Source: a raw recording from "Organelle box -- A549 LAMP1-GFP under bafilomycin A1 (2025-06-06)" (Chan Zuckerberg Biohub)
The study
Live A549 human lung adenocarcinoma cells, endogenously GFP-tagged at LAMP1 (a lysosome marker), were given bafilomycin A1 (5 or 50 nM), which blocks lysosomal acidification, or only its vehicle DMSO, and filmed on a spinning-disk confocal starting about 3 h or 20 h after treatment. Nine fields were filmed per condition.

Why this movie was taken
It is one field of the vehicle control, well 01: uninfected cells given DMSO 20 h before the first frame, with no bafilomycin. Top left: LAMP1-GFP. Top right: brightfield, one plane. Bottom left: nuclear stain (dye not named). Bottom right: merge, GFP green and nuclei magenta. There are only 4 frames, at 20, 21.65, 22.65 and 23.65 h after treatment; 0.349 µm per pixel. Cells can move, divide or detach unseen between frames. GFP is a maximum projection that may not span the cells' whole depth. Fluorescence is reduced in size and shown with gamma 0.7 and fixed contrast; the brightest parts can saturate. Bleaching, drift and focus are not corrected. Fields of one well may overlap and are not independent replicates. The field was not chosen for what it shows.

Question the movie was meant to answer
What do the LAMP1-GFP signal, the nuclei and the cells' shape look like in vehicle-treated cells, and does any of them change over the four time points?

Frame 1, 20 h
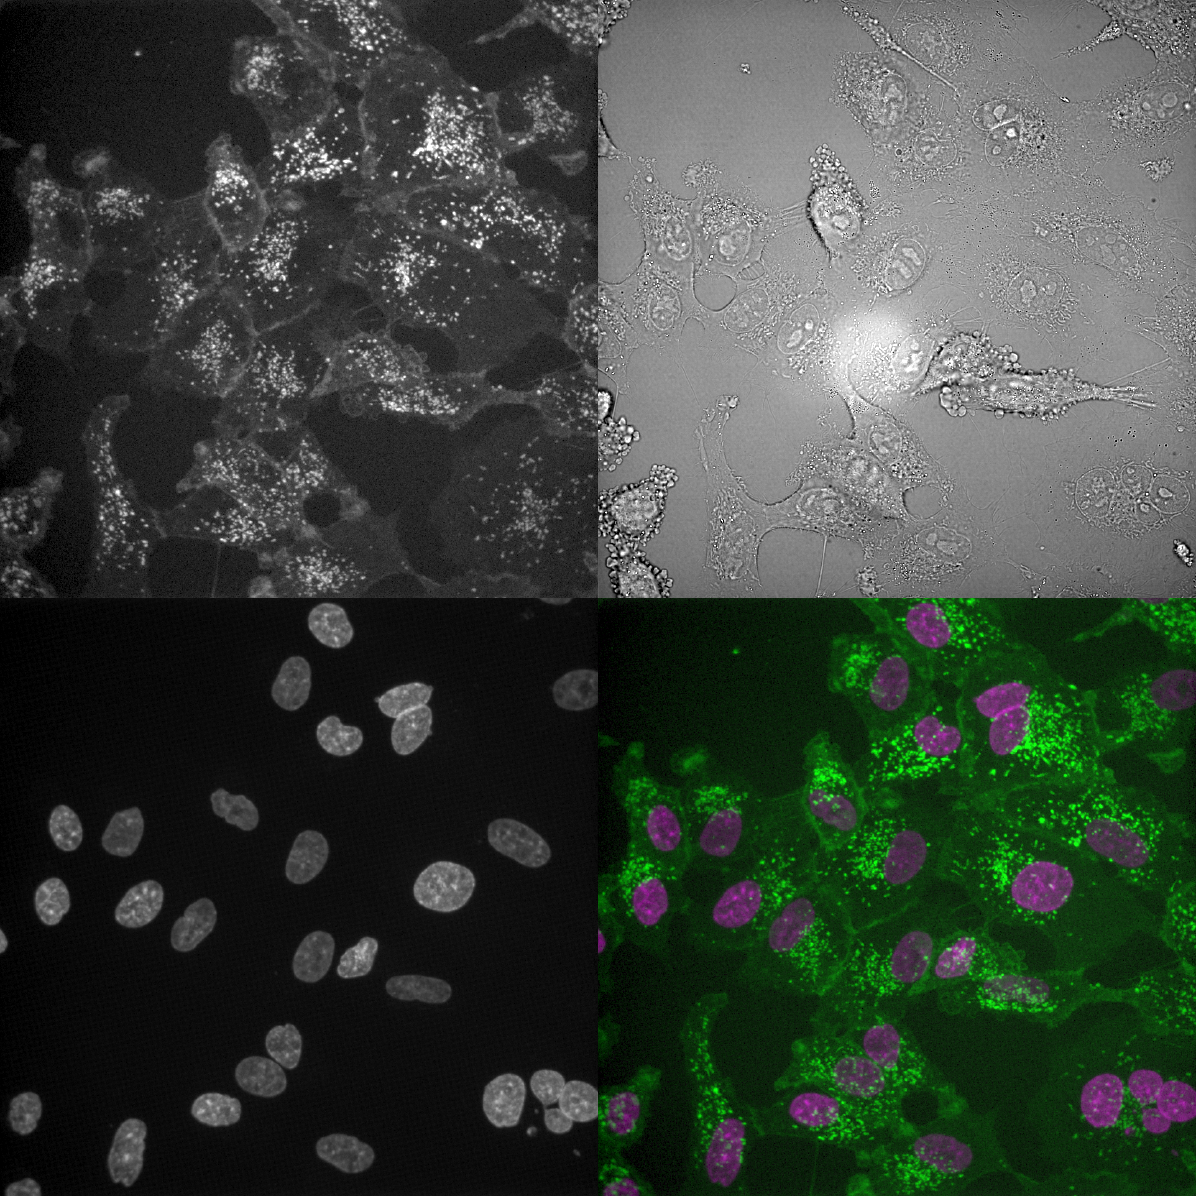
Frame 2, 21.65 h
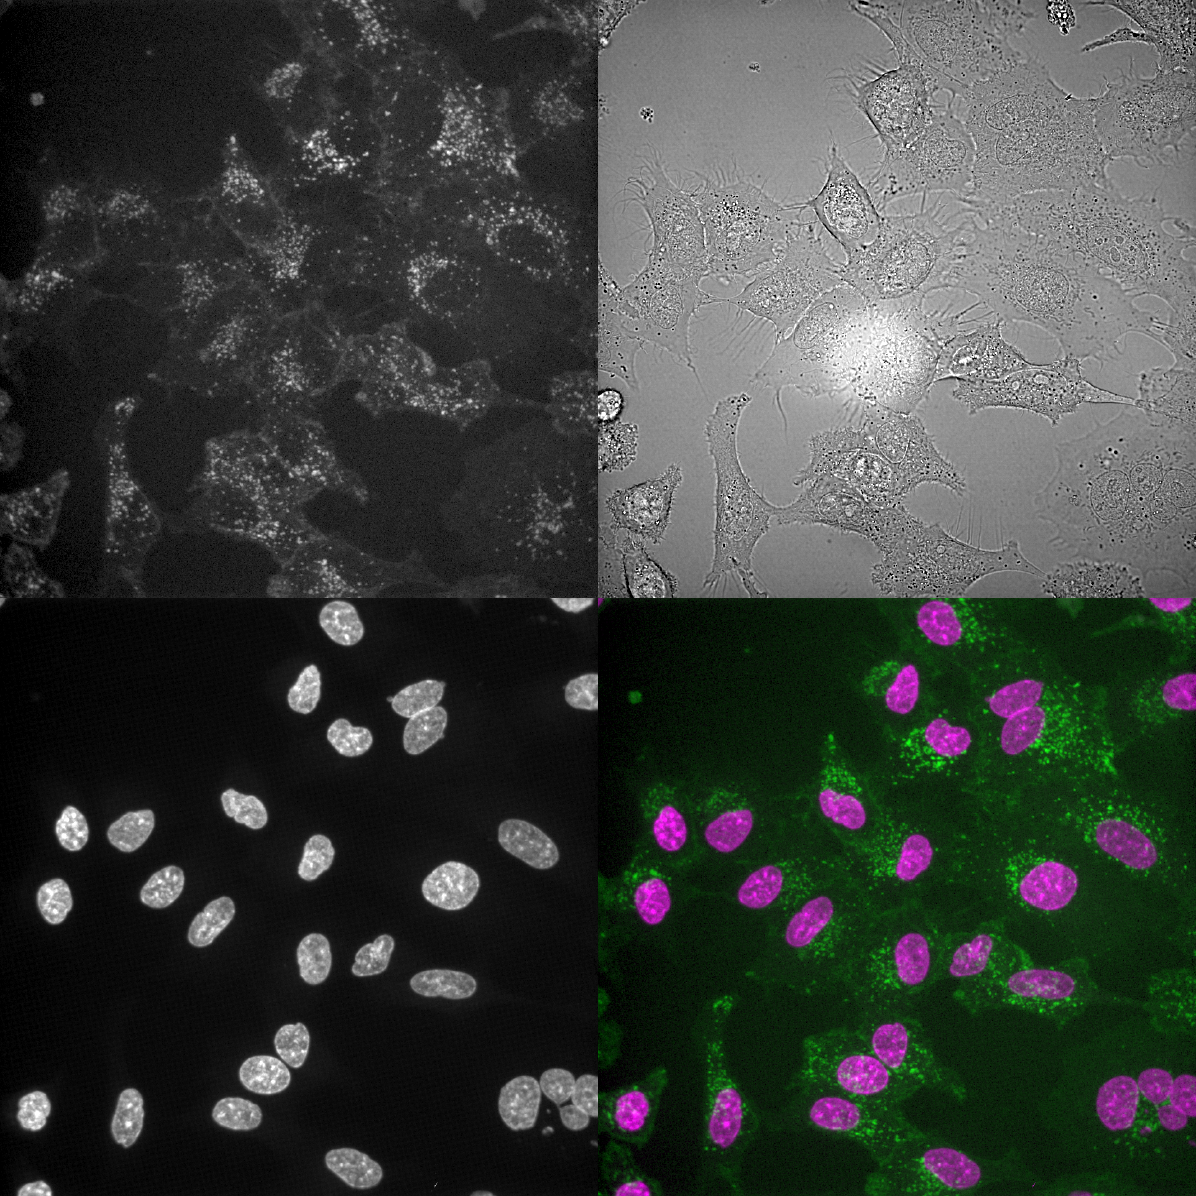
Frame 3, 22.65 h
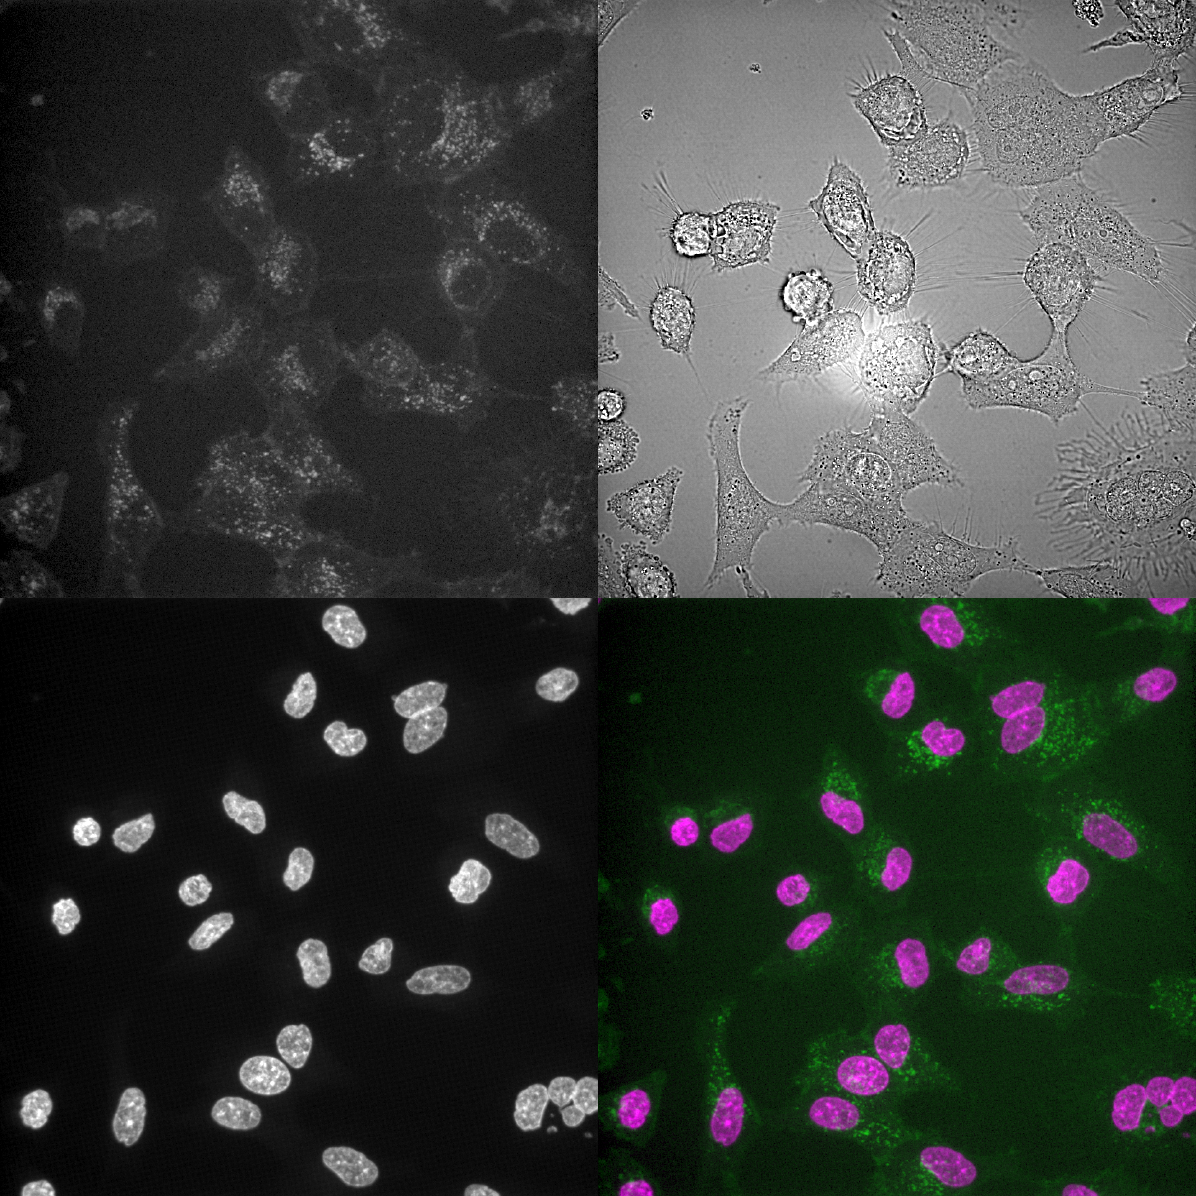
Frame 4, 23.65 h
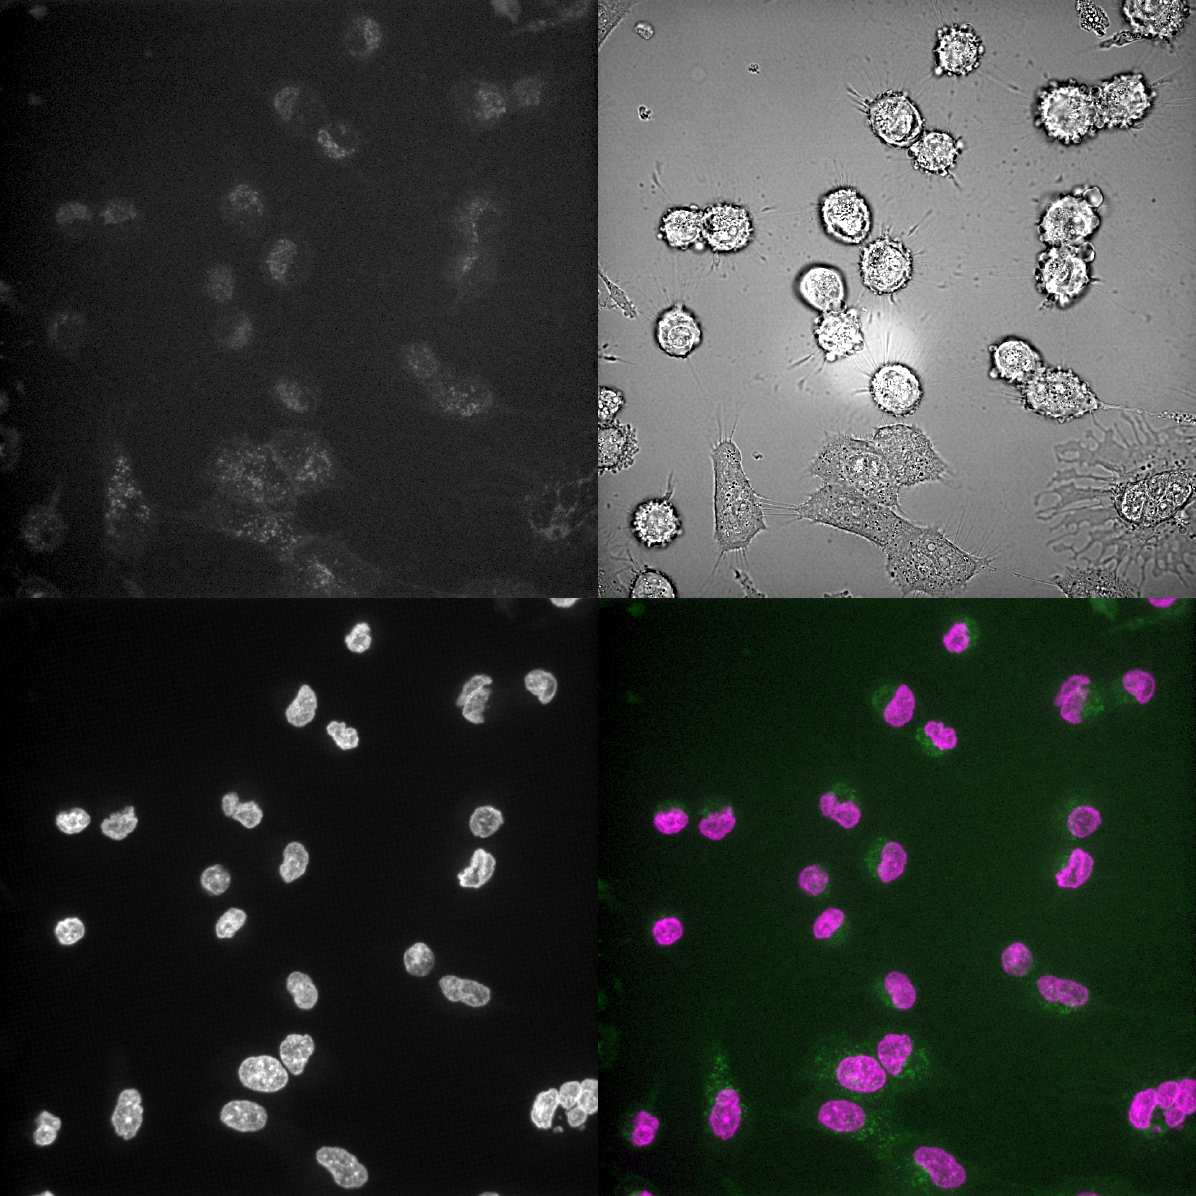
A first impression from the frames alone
Vehicle cells collapse in a staggered, spatially patterned order, and a lower group resists. Seen: a few cells contract by 21.65 h, mainly left and central cells are compact by 22.65 h, and nearly all upper cells are balls by 23.65 h, while several lower cells stay spread. The background predicts no shape change in DMSO. Inference: light plus nuclear dye is the leading suspect. The lower edge of the collapse is not clean: a lower-left cell rounds close to an elongated cell that stays spread. Dose alone may therefore not explain it, and cell-intrinsic adhesion or contractility may also matter.

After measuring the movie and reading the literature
Control cells ball up patchily, probably from light
Vehicle-treated control cells ball up patch by patch, and in one sister movie the patch (7 of 7 cells against 2 of 13 outside) matches a strip filmed by two overlapping camera fields, which points to light damage but does not prove it.

The decisive tests could not be run: there are no never-imaged cells, no dye-free cells and no graded light doses, and no opened field overlaps the main movie detectably. One overlap test came out against the favoured reading. In field 001001 at frame 3, only 1 of 8 overlap cells but 10 of 11 others had passed the rounding score (p=0.001).

What is seen is clear. Cells given only vehicle should stay flat, yet most upper cells in the main movie pull in, leave retraction fibres and become balls by 23.65 h, while several lower cells stay spread. After merging duplicate tracks, 14 of 15 upper and 3 of 8 lower cells were round, a split chosen after looking. A search over all straight splits still finds a division (p=0.014), and upper cells go left to right (Spearman -0.76, n=16). Nuclear shrinkage counts do not separate the zones (13/16 v 4/8, p=0.17). The lower-left exception is real and was already blebbing at the first frame.

The best clue to cause is one sister movie. Fields 001001 and 002001 share 41% of their width. In 002001, 7 of 7 tracked cells in the shared strip rounded, against 2 of 13 outside. Neighbouring cells are not independent, so the fairer test slides the strip over the field: p=0.025. LAMP1-GFP also faded more in the strip between the first two frames, before scored rounding, and brightness and saturation do not account for it. In 001002, the 2 tracked cells in the top 100 rows rounded and 1 of 18 below did, in the direction expected but too few to count for much.

Light damage is therefore the leading explanation for this well, and overlap a plausible reason for the patch in 002001. It is an inference from spatial association. For the main movie the overlap is unverified: its GFP-loss step is not significant in a free search (p=0.27). GFP loss does not predict rounding texture cell by cell in any field, so differences between cells probably matter too. The fields from two other wells did not round (0/23, 0/35), but one field each cannot show protection by bafilomycin or an effect of treatment time. The role of the nuclear dye is untested.

Light-induced loss of spreading, blebbing and retraction is known (PMC4686977), as is dose dependence (PMC12738901). The projection cannot create rounding seen in single-plane brightfield. The practical point is that late frames of this one DMSO well are not a clean baseline. Registering all nine fields, counting exposures per cell and predicting the edges would settle the overlap question.

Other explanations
1) Cell-intrinsic adhesion or contractility sets the order: about 0.15 as main cause, more as a modifier. For: the lower-left cell, mixed fates within zones, no cell-by-cell link to GFP loss. Against: 7/7 v 2/13 at a boundary fixed by registration. 2) A patch of stress unrelated to light (density, seeding, local medium) that happens to align with the strip: about 0.15. For: sliding-strip p is only 0.025, in one field. Against: GFP loss aligns there too. 3) Well-wide stress alone (DMSO, temperature, medium): about 0.05; does not predict a patch edge. The two wells that did not round are one field each. 4) Death spreading between neighbours: about 0.05; could blur or extend an edge. 5) Bafilomycin protection and 6) nuclear dye or near-UV versus GFP excitation: cannot tell; no suitable control was available.

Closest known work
Nearest opened: PMC4686977 (passages read). Illuminated fibroblasts lose spread area, bleb and retract, and one cell per gel was used to avoid repeated illumination of surrounding cells. Same shape change and concern; different cells, and no overlap map. PMC12738901 (PhotoFiTT, passages read): dose- and wavelength-dependent light damage in CHO and HeLa cells, stress rounding recognised; designed doses and mitotic timing. PMC11468280 (passages read): Hoechst live imaging, cannot exclude phototoxicity with high-resolution objectives. Search results only, not opened: PMC8718804, PMC10620154. Left as new: only a rounding patch that matches a measured field overlap in one movie; two searches found no such report, which is weak evidence of absence.

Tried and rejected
Placing the main movie against the opened fields: no credible registration. GFP-loss step in main: y=414, 0.50 to 0.65, permutation p=0.27; the post hoc upper-lower contrast adjusted for brightness is -0.22 (95% -0.40 to -0.04, blocks treated as independent), so the evidence is mixed. Same step search found the known overlap in 002001 (p=0.003), a positive control. Per-cell GFP loss as predictor of rounding texture: not significant in any of six fields. Overlap as predictor within 001001: failed and reversed at frame 3. Two tracks could end on one nucleus (1 in main, 2 in 002001, 2 in 001002), so the two zone contrasts were recounted after merging. Unfiltered registration gave spurious peaks and was discarded.

